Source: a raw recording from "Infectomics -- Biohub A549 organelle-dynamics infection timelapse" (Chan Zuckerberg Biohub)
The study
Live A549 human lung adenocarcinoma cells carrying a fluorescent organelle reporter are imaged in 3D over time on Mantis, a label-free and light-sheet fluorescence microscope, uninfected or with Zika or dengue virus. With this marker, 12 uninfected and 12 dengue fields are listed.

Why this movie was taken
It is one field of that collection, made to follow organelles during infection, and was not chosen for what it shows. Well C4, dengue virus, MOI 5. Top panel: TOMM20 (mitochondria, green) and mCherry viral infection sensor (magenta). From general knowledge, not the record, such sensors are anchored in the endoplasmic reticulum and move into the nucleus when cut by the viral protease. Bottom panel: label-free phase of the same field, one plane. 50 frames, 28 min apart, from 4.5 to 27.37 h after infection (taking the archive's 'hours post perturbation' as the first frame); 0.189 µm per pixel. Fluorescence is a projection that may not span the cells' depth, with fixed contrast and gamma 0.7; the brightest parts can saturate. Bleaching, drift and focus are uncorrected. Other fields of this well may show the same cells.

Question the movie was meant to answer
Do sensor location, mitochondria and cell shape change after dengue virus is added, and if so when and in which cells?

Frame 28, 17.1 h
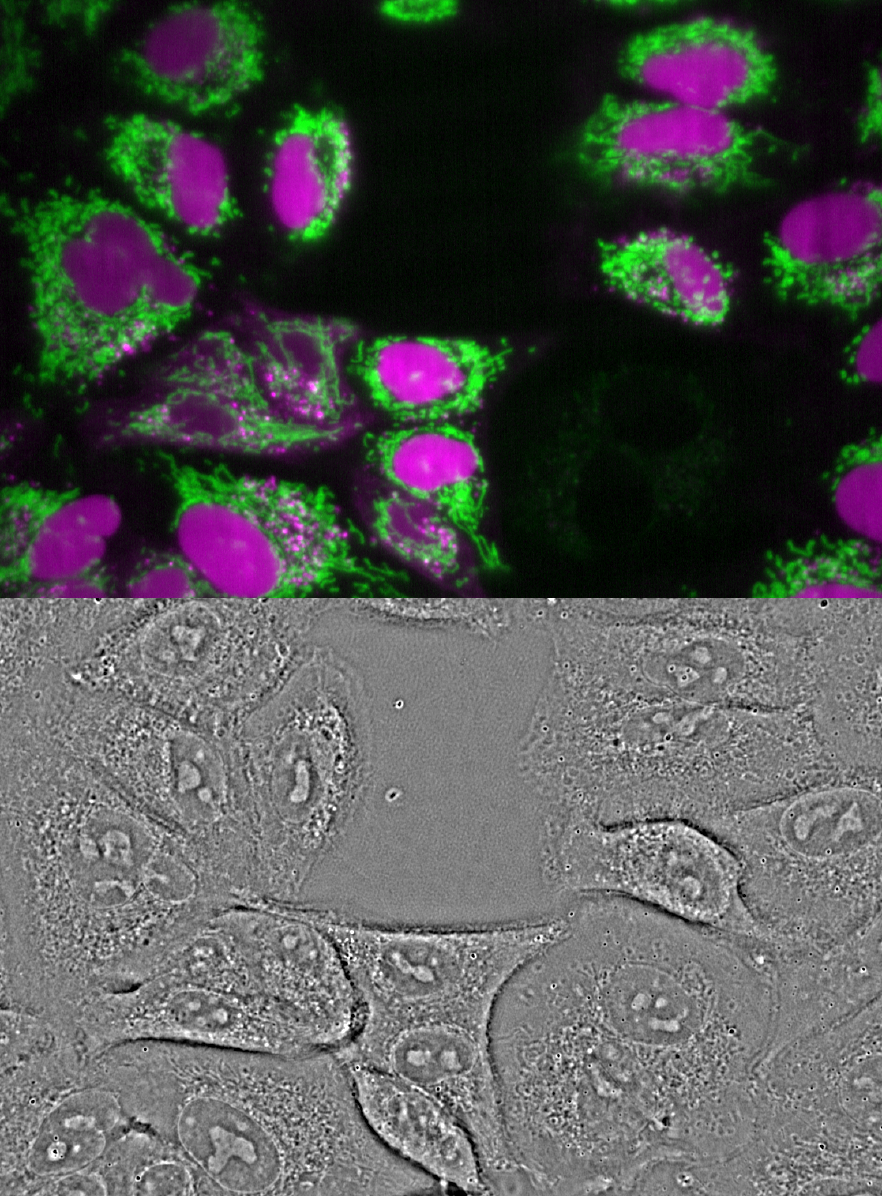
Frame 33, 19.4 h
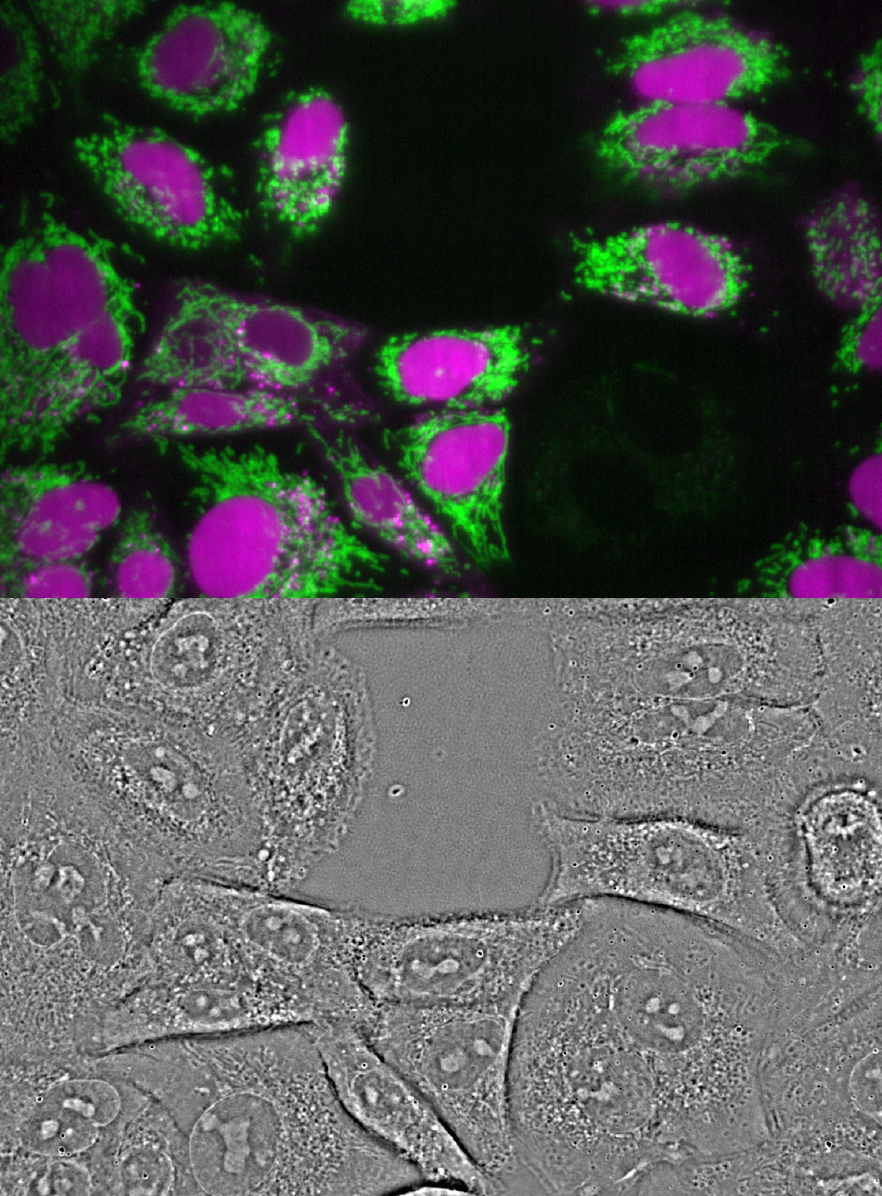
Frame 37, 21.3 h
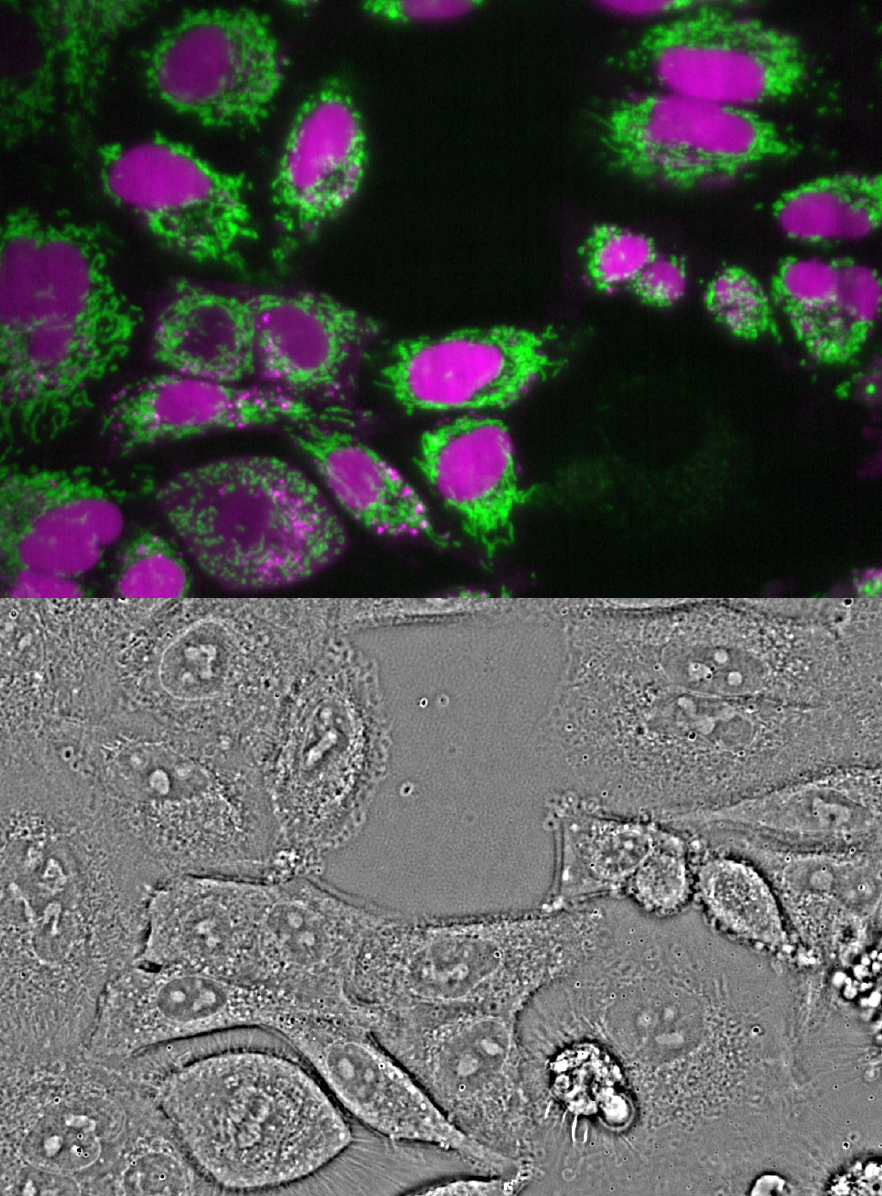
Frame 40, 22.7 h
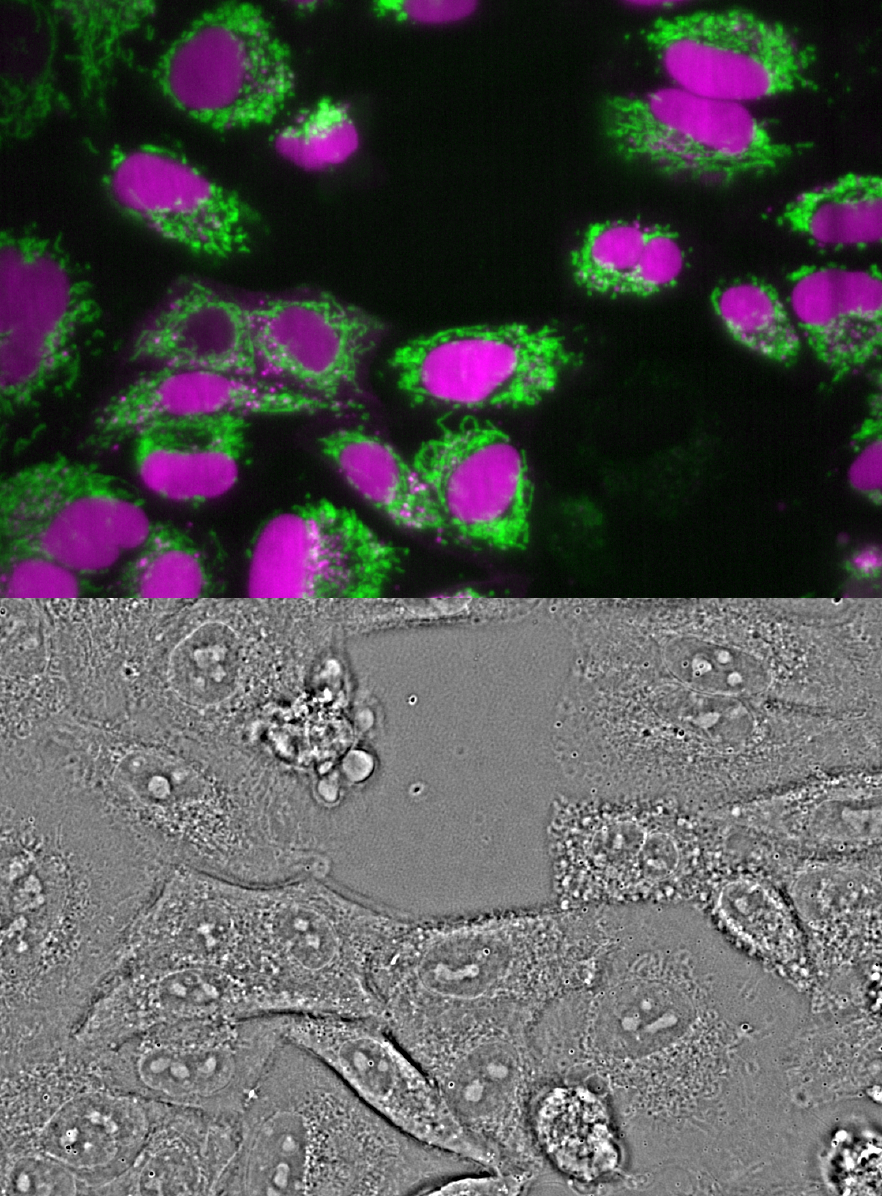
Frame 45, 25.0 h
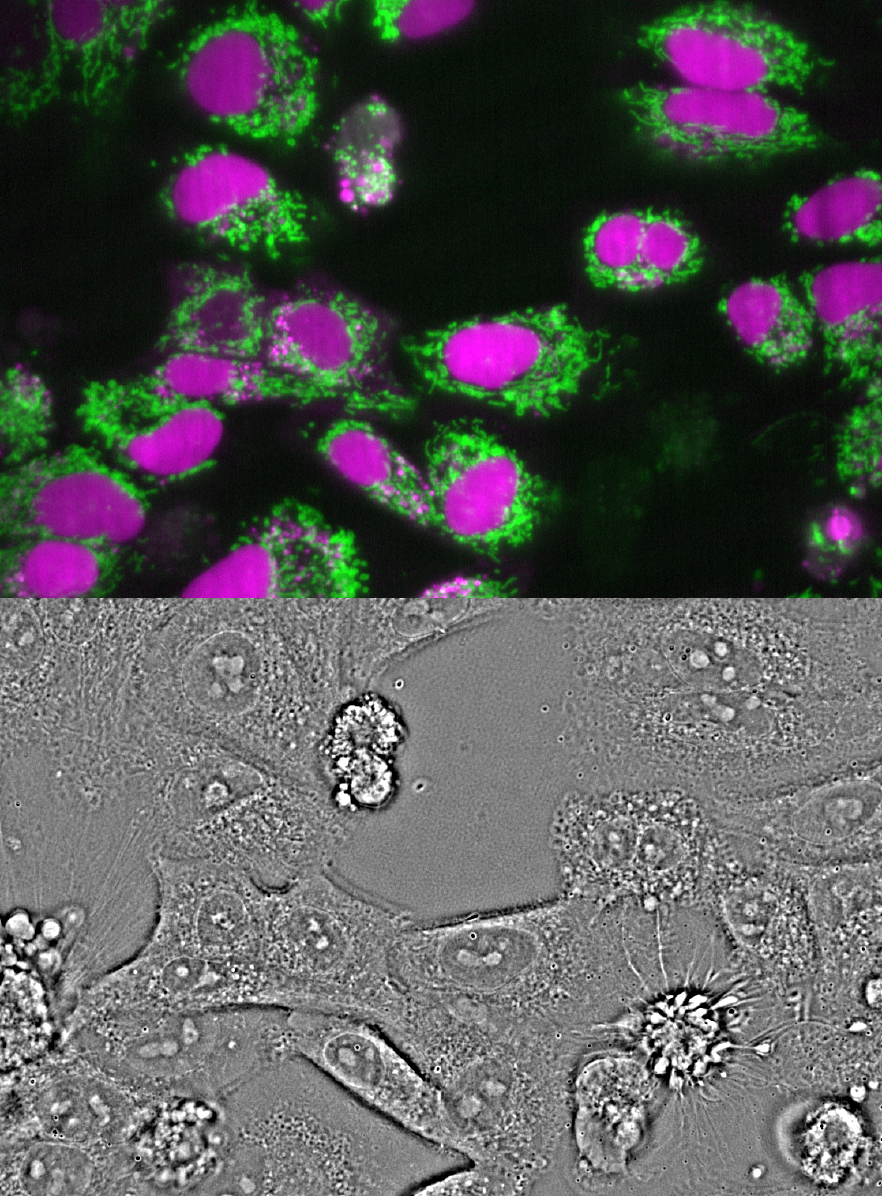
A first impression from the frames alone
Two neighbouring sensor-released cells divide abnormally within about two hours. Seen: the cell at the gap's right edge disperses its sensor at 19.9 h, makes three bodies by 20.8 h, then two share one outline with two nuclei. A nearby right-edge cell that rounded at 19.0 h yields a daughter that appears to hold two nuclear bodies. The divisions at 6.4-11 h each gave two ordinary daughters. Known: A549 cells sometimes have extra centrosomes and failed furrows. Inference: late infection may make spindle or furrow errors more frequent, but the numbers are very small and another late division was normal.

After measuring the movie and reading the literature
One infected cell divides in three, two rejoin
About 20 hours after dengue virus was added, one cell split into three and two of the pieces rejoined as a two-nucleus cell, but a failed division was also seen in an uninfected well, and these few movies give no evidence that the virus caused it.

The tests that would link this event to infection were not done: blinded scoring across wells, comparison before and after sensor release, and labels for spindle poles and chromosomes. The rough comparison possible here found no difference.

What is seen is one clear abnormal division out of the two proposed. The cell at the right of the gap had visible nuclear sensor from about 9.6 h. The sensor spread through the cell at 19.9 h, as expected when the nuclear envelope opens (inference). The cell was a sphere at 20.4 h and three bodies at 20.8 h. Two bodies then came to share one flat outline with two nuclei and the third stayed separate, all to 27.4 h. The nuclei were near equal, 80-90 µm² at frame 44. Their sum exceeds the mother's area just before division but hardly exceeds her area at frame 18, so area says little about DNA. A tripolar spindle and a regressed furrow are inferred.

The second cell divided in two. Its possibly binucleate daughter is at the image border, beside a light stripe, and the segmentation that splits it also splits its normal sister.

Could the display have produced this? For cell 1, projection alone could not: single-plane phase shows the same sphere, three bodies and two nuclei. Without a membrane marker, tight apposition remains possible. For cell 2, overlap in projection and the stripe could have. For the body without a visible nucleus in C4_002000, a projection missing part of its depth could have.

An uninfected cell furrowed, re-fused and stayed binucleate for about nine hours; another probably did. In C4_002000 a cell with faint nuclear sensor gave a binucleate daughter at about 8.5 h. Definite errors were about 2 of 23 dengue divisions and 1 of 23 uninfected (p = 1.0), counted by eye, unblinded, from reduced sheets. A modest effect cannot be excluded. The tripolar form itself was seen once in roughly 46 divisions and never in a control.

No paper accompanies the data. The nearest opened paper reports dengue-2 phenotypes in HeLa similar to Zika's extra centriolar foci (PMC5303270); spontaneous tripolar mitosis with cytokinesis failure is described in MCF10A (PMC13325660). What remains new is a single live example in an infected A549 cell, cause unknown.

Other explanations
1) Dengue raises the rate of multipolar division or furrow failure (0.15). For: PMC5303270 reports similar phenotypes to Zika's extra centriolar foci in DENV-2-infected HeLa; the only tripolar split seen (1 of roughly 46 divisions) was in a sensor-positive cell. Against: definite errors 2 of about 23 dengue and 1 of about 23 uninfected, Fisher p=1.0; with probables 3 and 2, p=1.0; main movie alone 1 of about 10 against 1 of about 23, p=0.52; even a hypothetical 4 against 1 gives p=0.35. Counts are approximate, by eye, unblinded, from reduced sheets, with little power; fields of a well may overlap.
2) The three bodies are two cells or debris (0.04). Against: a single sphere at frame 35; debris is separate.
3) Complete separation followed by fusion, or two tightly apposed cells, instead of furrow regression (0.2). The 28-min interval and absence of a membrane marker prevent a decision. The same limit applies to the control cases.
4) Cell 2's second body is a lobe, a neighbour's nucleus or stripe shading (0.55).
5) Stress from imaging light: untested, would act in both conditions.

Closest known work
Nearest, PMC5303270 (opened, selected passages): Zika gives extra centriolar foci and multipolar spindles in HeLa and CHME-5; the abstract reports similar phenotypes in HeLa with DENV-2. Same: flavivirus infection and abnormal spindle poles. Differs: fixed cells with centriole markers, not A549, and no live fate of daughters in the passages read.
PMC13325660 (opened, selected passages): spontaneous multipolar mitosis in MCF10A at about 1-2%, mostly tripolar, progeny surviving, with cytokinesis failure during or after tripolar mitosis supported by live imaging. Same: a three-way division with failed separation and surviving daughters. Differs: uninfected, another line.
Left as new: one live example in a dengue-sensor-positive A549 cell, with no cause shown.
Not opened, abstracts only: PMC6721694 (multipolar divisions of heated cancer cells), PMC4891019 (cytokinesis regression after chrysotile), PMC2719800 (multipolar anaphase is very rare in the colorectal cancer cells studied).

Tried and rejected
Watershed splitting as a test for two nuclei failed its control: it split a normal nucleus. Nuclear area as evidence of extra DNA is unreliable: the mother measured from 141 to 237 µm² between frames 30 and 18. Thresholding frame 36 gave no stable three-body segmentation; the three objects at the highest threshold (105, 64, 37 µm²) are fluorescence patches, so "three bodies" rests on the images, phase above all. A box test for the body without a nucleus in C4_002000 failed through neighbouring nuclei: maximum red 0.62-0.99. That case rests on a check and the small phase sheet, because the zoomed phase view returned no picture. An aborted earlier mitosis of cell 1 at frames 8-10 was rejected: phase shows an intact nucleus. The pair at frames 29-31 of C4_000001 was not scored as an error since a furrow stays visible for hours, though the nuclei later lie side by side in an unclear outline; scoring it as an error would raise the dengue count by one. Dengue well B2 was not opened (no sensor). No budget remained to re-score mitoses with a saved event list.

